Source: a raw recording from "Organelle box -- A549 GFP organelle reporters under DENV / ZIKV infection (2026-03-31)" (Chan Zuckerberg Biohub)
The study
Live A549 human lung adenocarcinoma cells, each well carrying one GFP-tagged organelle marker, were imaged in 3D every 6 h on a spinning-disk confocal in two uninfected wells, a dengue well and a Zika well. The collection allows organelles to be compared across these conditions.

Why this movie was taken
It is one of 9 fields filmed with the EEA1 marker in the Zika well (D3); dengue (C3) and uninfected (A3, B3) fields share its layout and fixed contrast. It was not chosen for what it shows. Left: GFP-tagged EEA1, marking early endosomes, as a maximum projection that may not span the cells' whole depth, gamma 0.7; the brightest parts can saturate. Right: label-free phase of the same field, one plane. Four frames, at 0, 6, 12 and 18 h after the first; filming began a few hours after virus was added, dose not given. 0.352 µm per pixel. No channel shows which cells are infected. Cells can move, divide or detach unseen between frames; bleaching, drift and focus are uncorrected. Fields of one well may overlap and are not independent replicates.

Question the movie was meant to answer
Do the number, brightness or distribution of EEA1 spots, or the cells' shape and number, change over 18 h in the Zika well, and does any change differ from the dengue and uninfected wells?

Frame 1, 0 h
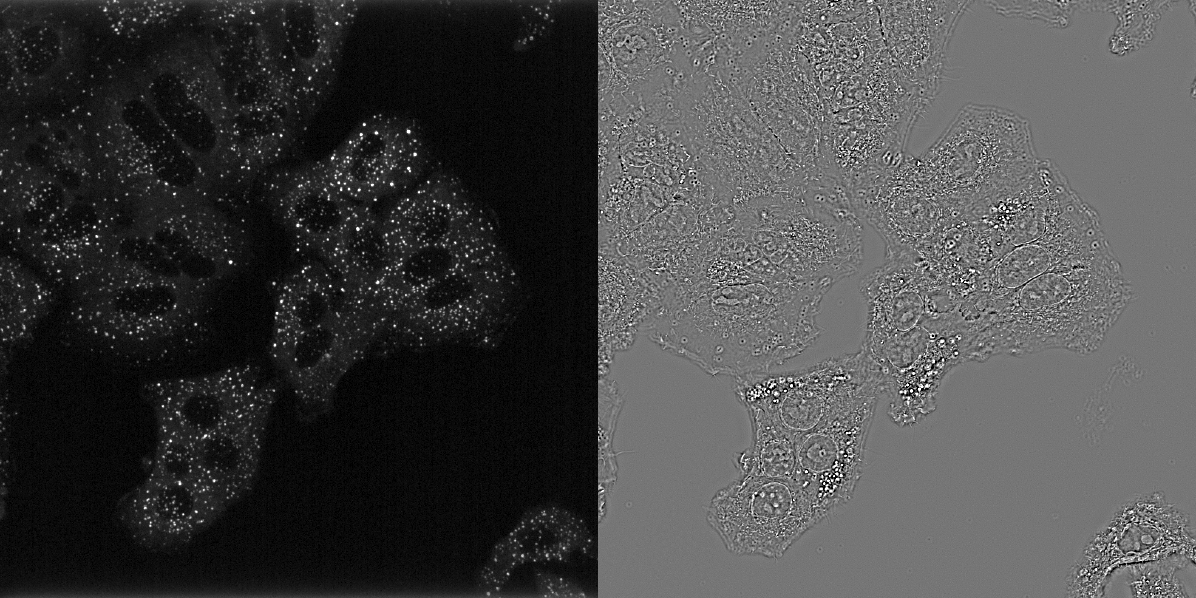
These A549 cells keep a dispersed population of early endosomes, the sorting stations that receive material taken up at the plasma membrane. EEA1 docks there by binding active Rab5 and the lipid PI3P, and it tethers incoming vesicles so they can fuse; cargo then recycles or moves on toward lysosomes. The GFP-EEA1 spots therefore report membrane-bound marker, while the haze between them probably includes the unbound cytosolic pool. From other work in Vero cells, Zika enters by clathrin-mediated endocytosis, meets EEA1 endosomes within minutes and fuses in acidic late endosomes (PMC6500006); flaviviruses then replicate on ER membranes. With virus added hours ago, much of the first entry wave may already have passed, so the series mainly tests whether later infection alters this compartment or the cells' survival.

At this point the cells look intact: they lie flat in cohesive islands beside bare substrate, and where the focal plane crosses them the nuclei have smooth outlines and distinct nucleoli. Discrete endosomes fill the cytoplasm around the dark nuclei in most cells, although some broad upper cells already hold a group beside the nucleus, so local grouping is part of the starting state. Their brightness differs between neighbours, being stronger in the central and lower islands than in the broad, thin cells next to them, perhaps through reporter expression or cell thickness. Several cells also hold packed refractile granules, possibly lipid droplets or vacuoles. Nothing here identifies infected cells, so this is a starting reference rather than an uninfected baseline.

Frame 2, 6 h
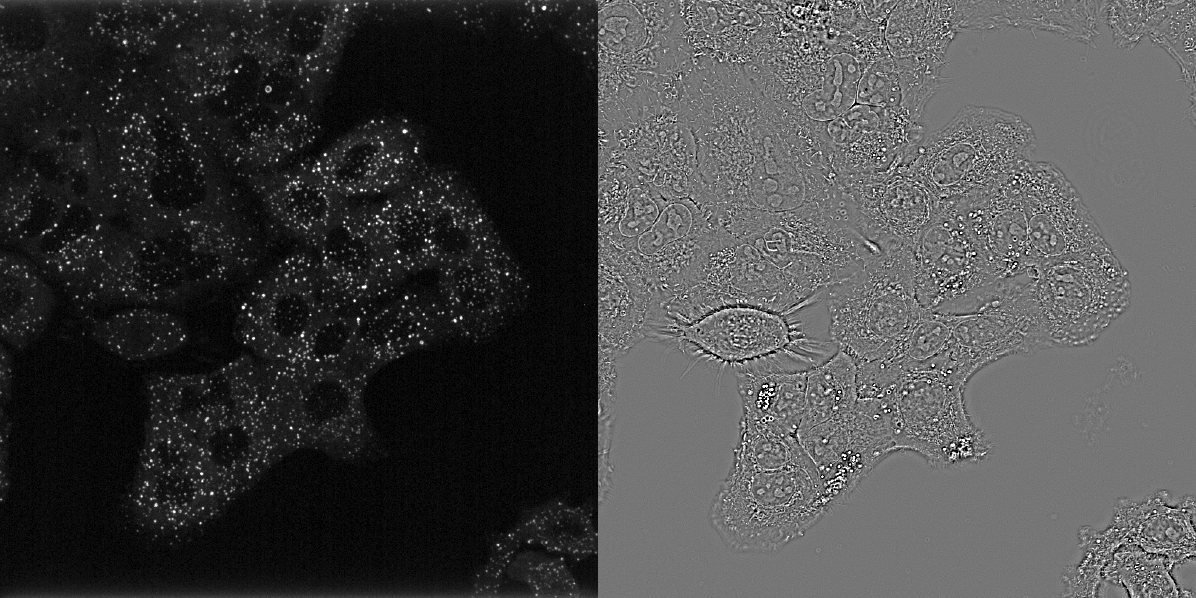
The cells are migrating, spreading and probably dividing, while their early endosomes persist as a dispersed population. The central and lower islands, linked at 0 h by only a thin, endosome-poor lamella, now join broadly into one sheet; its nuclei have risen from about 12 to 15, counted by eye, so division or arrival of neighbours accompanies spreading, and cell cover grows from about 56% to 60% of the field.

One cell between the islands has contracted, probably the broad, flat one that lay there before. It is now a compact lens anchored by retraction fibres, the adhesive strands left when a cell margin pulls in. Its GFP-EEA1 haze shows no clear dark nucleus and its endosomes lie mostly toward the rim, which fits mitotic rounding after nuclear envelope breakdown, but overlying cytoplasm could mask the nucleus, and early detachment or stress-driven contraction is also possible. Similar contracted cells occur in an uninfected field, so the shape alone is no sign of Zika.

Elsewhere EEA1 still marks many small spots, at almost unchanged density and brightness, with no obvious collapse towards nuclei or widespread loss. One cell in the upper group has a ring-shaped endosome about 2 µm across, lying over or under its nucleus, probably an enlarged early endosome or macropinosome with EEA1 on its membrane. One such structure does not indicate a Zika effect. A dark granular clump, perhaps debris or a dying cell, has also appeared over the upper group.

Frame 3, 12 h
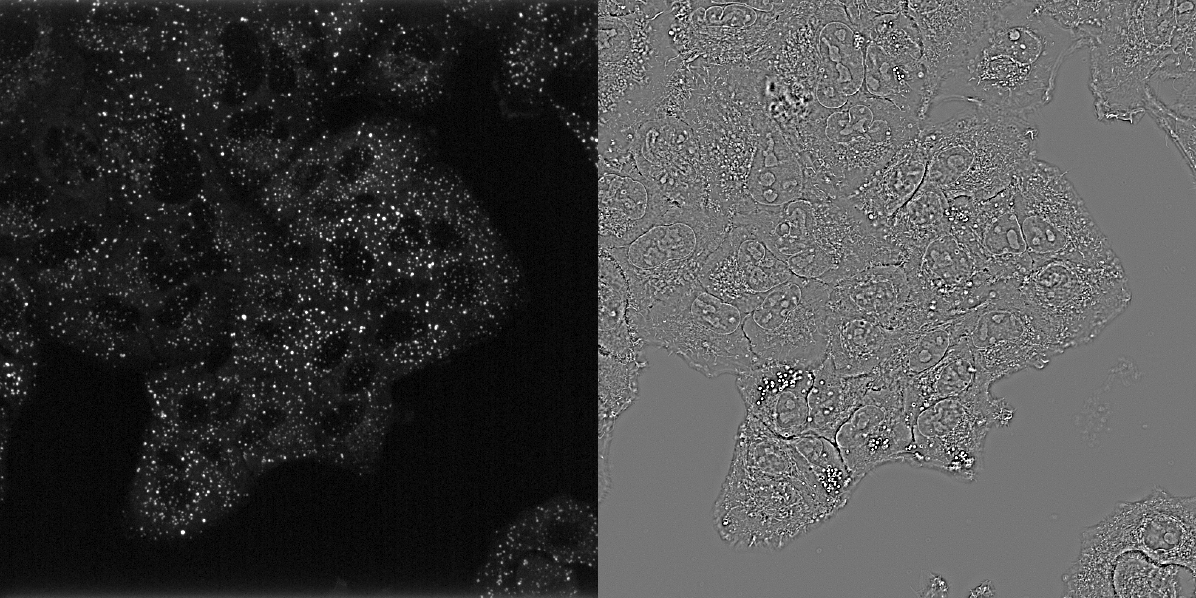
The cells probably keep dividing while they spread and seal their contacts, so the culture is growing denser with no sign of widespread virus-induced death. The contracted cell has gone, and two flat cells with neighbouring nuclei lie where it was. Mitotic rounding is therefore now the likeliest reading of the 6 h shape, although the division itself fell between frames and neighbours could have moved in. In the central and lower islands the nuclei rise from about 15 to 19 by eye, and the upper group now joins them in one nearly continuous sheet. Cells at the upper right have advanced onto bare substrate, and cell cover reaches about 67%.

Early endosomes remain separate and mostly dispersed. The central cells hold more EEA1 spots in the same area, but typical spot brightness is unchanged and the density per cell-covered area rises only slightly over the whole field, from about 44 to 47 per 1000 µm². More cytoplasm packed into the area explains this without greater Rab5- and PI3P-dependent recruitment. The ring-shaped endosome is no longer evident, so it may have matured, shrunk or moved.

One lower cell shows more refractile granules beside its nucleus than at 6 h, possibly lipid droplets or vacuoles, but granules were already packed along this margin at 0 h. A dark granular clump within the upper group is probably debris or an isolated dying cell, perhaps the one that lay higher up at 6 h. Without an infection marker, neither can be attributed to Zika.

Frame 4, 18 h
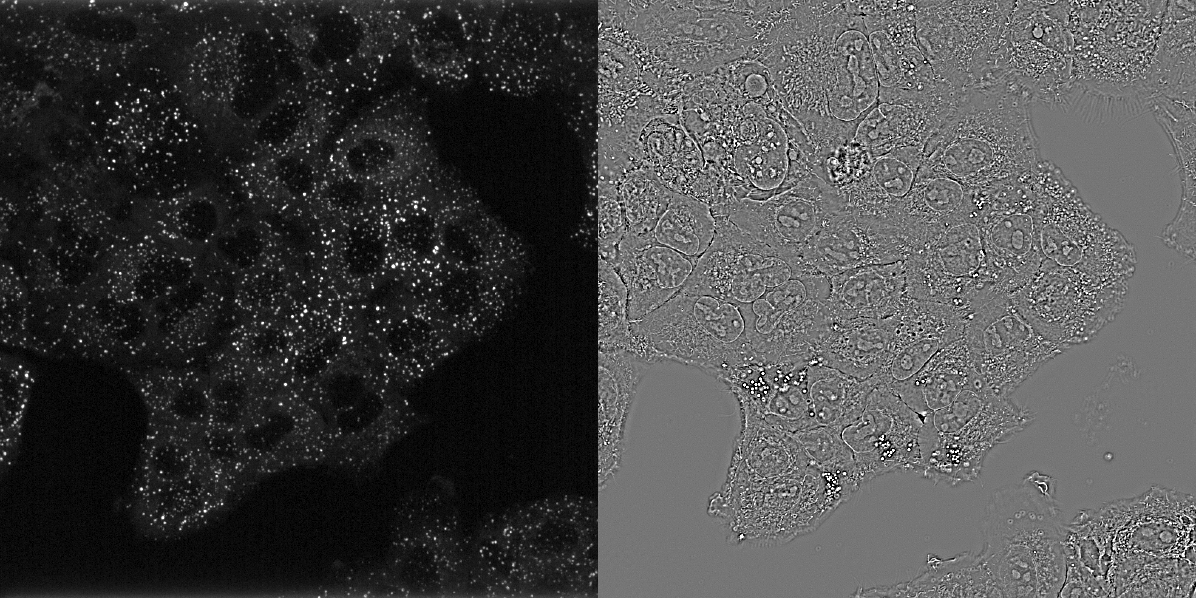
Most of the sheet stays alive, adherent and motile through the last interval and keeps its dispersed endosomes, but one large upper-left cell changes sharply. At 12 h it was broad and flat, with a lobed nucleus and endosomes spread around it. Now brighter EEA1 spots crowd beside and partly over a rounded compartment about 19 by 29 µm, and the haze around them has dimmed to roughly 70% of its 12 h level, while haze elsewhere is unchanged. The compartment overlaps the nucleus's earlier place and contains several bright inclusions, so it is probably that nucleus with altered contents; a vacuole or engulfed cell is possible. Endosomes merging or gathering while the cytosolic pool falls would fit a stressed or failing cell, although a change in shape or thickness could contribute.

Elsewhere EEA1 still marks separate spots of unchanged typical brightness, so its membrane recruitment persists without general loss, swelling or perinuclear collapse. A cell near the upper right edge has fine, dim spots over a stronger haze, probably reflecting reporter level, thickness or focus rather than weaker Rab5 or PI3P signalling.

The cells continue to rearrange: flat cells have entered at the lower right, the upper right margin trails fine fibres suggesting retraction, and cover reaches about 72%. The central and lower islands still hold about 19 nuclei, so growth there has paused or is too small to count. The refractile granules persist in lower cells, spreading away from one nucleus.

Over 18 h this field gives no clear field-wide endosomal change or widespread cell death, and one affected cell without an infection marker cannot be assigned to Zika.

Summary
EEA1 binds active Rab5 and PI3P on early endosomes and tethers incoming vesicles for fusion. The GFP-EEA1 spots thus report where these A549 cells hold membrane able to receive endocytic cargo. At 0 h, flat, cohesive cells carried many separate endosomes, with spot brightness differing between neighbours. By 6 h the central and lower islands, first linked by a thin lamella, had joined broadly, and one cell had contracted onto retraction fibres. At 12 h, flat cells with neighbouring nuclei occupied its place, making mitotic rounding the likeliest reading, though the division itself was not captured. Nuclei in the central and lower islands rose from about 12 to 15 to 19 and then held at 19, while cell cover grew from about 56% to 72% of the field, probably through both proliferation and migration. At 18 h most cells remained adherent with dispersed endosomes, consistent with continued EEA1 recruitment, but one large upper-left cell had brighter, crowded spots over a dimmer haze. Uptake, cargo sorting and viral entry were not measured.

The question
The movie answers partly. EEA1 spots rise in number mainly because cells cover more area: density per cell-covered area goes from about 43 to 50 per 1000 µm², with typical brightness unchanged and no general enlargement or perinuclear clustering. The two uninfected fields examined rose similarly (about 46 to 53 and 49 to 57), whereas two dengue fields (50 to 45 and 41 to 38) and another Zika field (53 to 49) fell slightly. The virus wells therefore show no shared, clear departure, and the small falls could come from focus, crowding or bleaching. Cover grew in every field, by less in the dengue fields than in the uninfected ones, and without extensive death here; confluent fields have little room to grow. With one well per virus, few fields, unknown dose and no infection marker, this cannot show that Zika has no effect. In other work, wild-type A549 cells kept their confluency for six days after low-dose Zika, so survival here need not mean absence of infection (PMC7349056).

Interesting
1. One upper-left cell has a large rounded compartment with inclusions at 18 h. Its typical EEA1 spots are about 1.5 times brighter than at 12 h and its haze is dimmer, unlike the rest of the field. The compartment overlaps the place of its earlier lobed nucleus, so an altered nucleus in a stressed cell is likeliest, with a vacuole or engulfed cell possible. Confidence is moderate for the change and low for its cause. A DNA dye, a membrane label and 3D sections, with viral envelope or NS3 staining, would distinguish these.

2. A compact, dark granular clump lies over the upper group at 6 h, with similar ones in the upper sheet at 12 and 18 h, each about 30 µm from the last. It may be one dying cell or piece of debris carried by neighbours, so isolated death is possible. Confidence is moderate for debris and low for any viral cause. Caspase-3/7 and membrane-permeability dyes with faster imaging would test this.

3. Refractile granules persist in some cells from 0 h and may be lipid droplets, which flaviviruses are known to exploit (PMC7662613). Strongly refractile points per cell area roughly double by 18 h here and rise in the dengue and other Zika fields, but fall or stay level in the two uninfected ones. Overall phase contrast also rises in the virus fields, and one uninfected field began rich in granules, so focus or thickness may explain this. Confidence is low. Neutral-lipid and lysosome dyes across infected and uninfected wells would test it.

